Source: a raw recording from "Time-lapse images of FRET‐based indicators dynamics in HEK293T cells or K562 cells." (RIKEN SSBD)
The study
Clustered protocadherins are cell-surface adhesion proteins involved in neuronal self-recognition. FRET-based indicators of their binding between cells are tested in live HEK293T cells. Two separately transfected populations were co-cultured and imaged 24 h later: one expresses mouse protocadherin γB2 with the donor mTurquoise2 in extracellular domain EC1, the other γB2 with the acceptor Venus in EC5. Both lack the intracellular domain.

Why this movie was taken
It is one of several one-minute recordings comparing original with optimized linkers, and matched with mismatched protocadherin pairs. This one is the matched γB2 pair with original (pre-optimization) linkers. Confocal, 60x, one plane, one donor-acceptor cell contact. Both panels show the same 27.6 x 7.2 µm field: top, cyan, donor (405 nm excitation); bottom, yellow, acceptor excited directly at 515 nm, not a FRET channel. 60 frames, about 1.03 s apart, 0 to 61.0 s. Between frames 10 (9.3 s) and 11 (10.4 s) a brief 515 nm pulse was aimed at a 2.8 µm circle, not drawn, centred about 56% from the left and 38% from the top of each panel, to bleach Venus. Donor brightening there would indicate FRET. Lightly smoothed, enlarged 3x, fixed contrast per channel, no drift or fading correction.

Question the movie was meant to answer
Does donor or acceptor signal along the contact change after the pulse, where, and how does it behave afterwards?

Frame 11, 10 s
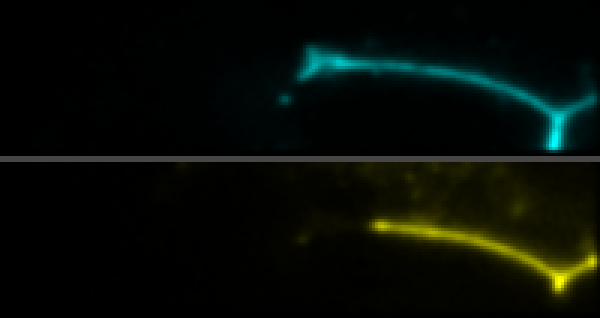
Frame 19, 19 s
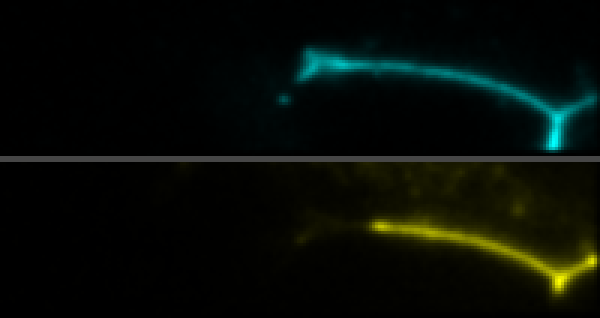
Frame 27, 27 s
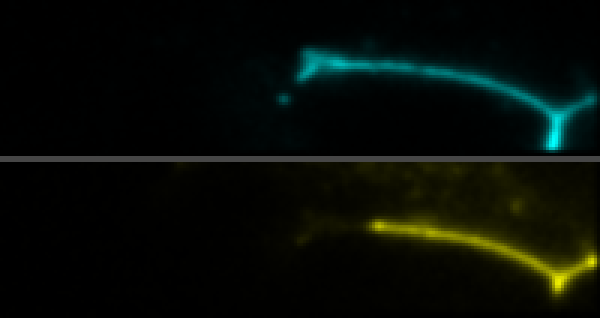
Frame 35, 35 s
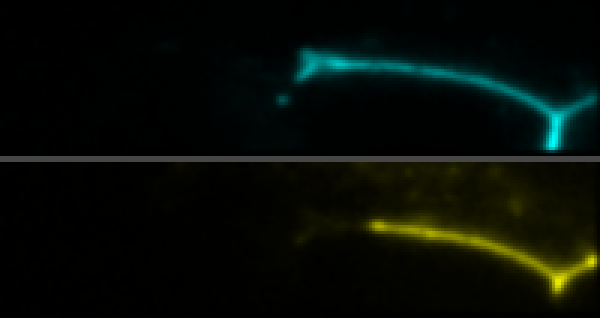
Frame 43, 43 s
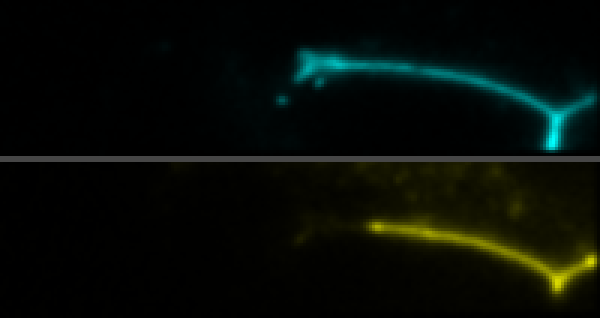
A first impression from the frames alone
The unbleached arc loses about a fifth of its Venus without the donor rise that FRET predicts; slow donor bleaching could explain this and the sagging gain. The notes record about 20% Venus loss along the unbleached arc from imaging, with its donor steady within about 1%. In the bleached stretch the donor gain slips from about 20% to about 15% with no Venus recovery. If removing 93% of Venus dequenches the donor by 20%, losing a fifth should raise the arc donor by roughly 4%. One hidden process could reconcile both: about 4% donor bleaching cancels dequenching on the arc and pulls the bleached stretch from 1.20 to about 1.15. This would revise the notes' view that imaging hardly touches the donor. Alternatives are that imaging bleaches mainly Venus not paired with donor, that part of the pulse-induced gain is reversible donor photoactivation, or that drift and focus explain the late drop.

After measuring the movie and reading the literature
Small missing donor brightening outside a bleached spot
Away from the bleached spot, imaging destroys about a fifth of the acceptor dye while the donor brightens by only 1-3% rather than the 4-5% predicted; slight donor fading could explain this, but there is no donor-only control and cell movement produces errors of the same size.

The control that would settle this, donor-only contacts imaged identically, is absent, so the cause is untested.

Donor protocadherin brightens when its Venus partner is destroyed. The first reader noted that imaging also destroys Venus on the rest of the contact, apparently without donor brightening, and proposed that a 4% donor fade explains both this and a sagging gain in the bleached stretch.

The Venus loss is real: the arc ends at 0.78. Its donor is not flat; it ends 1.0-2.7% above baseline depending on band position and on whether sum or peak is used. The bleached stretch predicts 4.0-4.7%, or about 3.6% if calibrated on the wedge. Something is missing, but only 1-4 points, and part of it is already missing immediately after the pulse, which slow fading cannot explain. After the pulse, peak donor rises 3.1%, close to the 3.6% expected.

The sag is also real in this movie. After fitting local sliding, the narrow part falls 2.2-2.6% and the wedge 2.7-5.2%. But corresponding bleached stretches sag in only 1 of 4 other movies (+8, +2, 0, -7%). With little Venus left, dequenching cannot mask fading there; the five-movie mean, -0.3 +- 2.7%, makes a general 4% fade unlikely without excluding 2-3%.

The reader's proposed test is divided. The Venus-poor stem averages about -2% but runs from +1 to -4% with the window. A tracked, Venus-poor donor punctum rises about 2.5%.

Across five movies, 5 of 7 unbleached segments brighten less than predicted under every shift tried; the other 2 are ambiguous. Those contacts bend and refocus, and several partly bleached flanks show no deficit. Smoothing, clipping and single-plane drift could together generate discrepancies of this size in the main movie.

The source, PMC8593154, measures the bleached circle and uses only ten frames on either side of the pulse, so slow changes hardly touch its FRET values. Fig. 2d is captioned as a time plot but could not be viewed. The nearest known work, PMC2571114, already requires correction for donor bleaching, image shift and incomplete acceptor bleaching; PMC3072413 describes photoactivation of cyan proteins. Only the magnitude here is new.

Verdict: a small shortfall with an ordinary, unresolved cause. Donor fading of at least 1.5% is a component with 40% probability; a single 4% fade uniting both signs has 10%.

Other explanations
1) Drift, shape and focus errors plus FRET varying along the contact, alone: 40%. For: block gains from -3 to +5% along one arc; slopes up to +-8% in other movies; predictions that differ between wedge and narrow stretch. Against: all 5 clear segments of 7 err in the same direction; sag survives fitted sliding; Venus per donor is not lower on the arc (823/529 versus 975/728).
2) Unpaired, out-of-focus or non-accepting Venus lost preferentially: 12%. For: shortfall partly present at the pulse. Against: several partly bleached flanks show no deficit (gain per Venus loss 0.37 in post 190222_06 x158-165 versus 0.38 in its centre; 0.22 in pre 190222_06 x130-141; 0.24-0.26 at this movie's edge), though blur alone imposes such a line close to the edge. Other flanks do show one (0.19-0.20, and -0.03 at post 190222_06 x114-119).
3) Several acceptors per donor as sole cause: under 3%; lowers the prediction only from 4.7 to 4.0%.
4) Reversible donor photoactivation by the pulse: 5%. It would inflate the calibration and relax as a sag, but the sag is in only 1 of 4 other movies; no bleached donor-only membrane exists to test it.

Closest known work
Nearest: PMC2571114 (AccPbFRET, opened at passages), which states that donor photobleaching during acquisition, image shifts and incomplete acceptor bleaching must be corrected, uses donor-only samples for the donor factor, and gives FRET as proportional to available acceptor for indiscriminate bleaching with at most one acceptor per donor. Same issue; differs in being a general method. Left as new: only the size of the discrepancy in these recordings.
PMC3072413 (opened at passages): CFP and Cerulean brighten 10-15% after YFP-wavelength light without YFP; mTurquoise2 was not mentioned in the passages returned.
PMC5607329 (opened at passages): with mTurquoise2 donors, YFP is prone to photobleaching, and unequal bleaching causes false FRET changes that are hard to correct.
PMC8593154 (source, opened at passages): same experiment; arc not analysed in the passages read.

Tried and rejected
Fixed regions: drift makes the wedge sag larger. My first draft attributed most of the sag to sliding; fitting the slide instead of assuming it left 2-5%, so that is withdrawn. Gross defocus: ridge width within about 2% of baseline. Many-acceptor concavity: too small. The donor-only-looking diagonal in post 190222_06 is not a usable control: Venus falls to 0.48 and the traced band slides about 3 px. Halo step on the far arc (3-7% Venus loss, donor +0.5 +- 1%) is too weak to test linearity. Processing: each frame is lightly smoothed, enlarged and clipped at black and white with fixed linear contrast, in one plane. Smoothing mixes bleached and unbleached membrane near the edge and forces a linear relation there; the pixel clipping is small (2-5 raw stem pixels); an unknown subtracted black level could bias ratios slightly; single-plane imaging cannot exclude a few per cent of refocusing. Together these could produce the discrepancy.

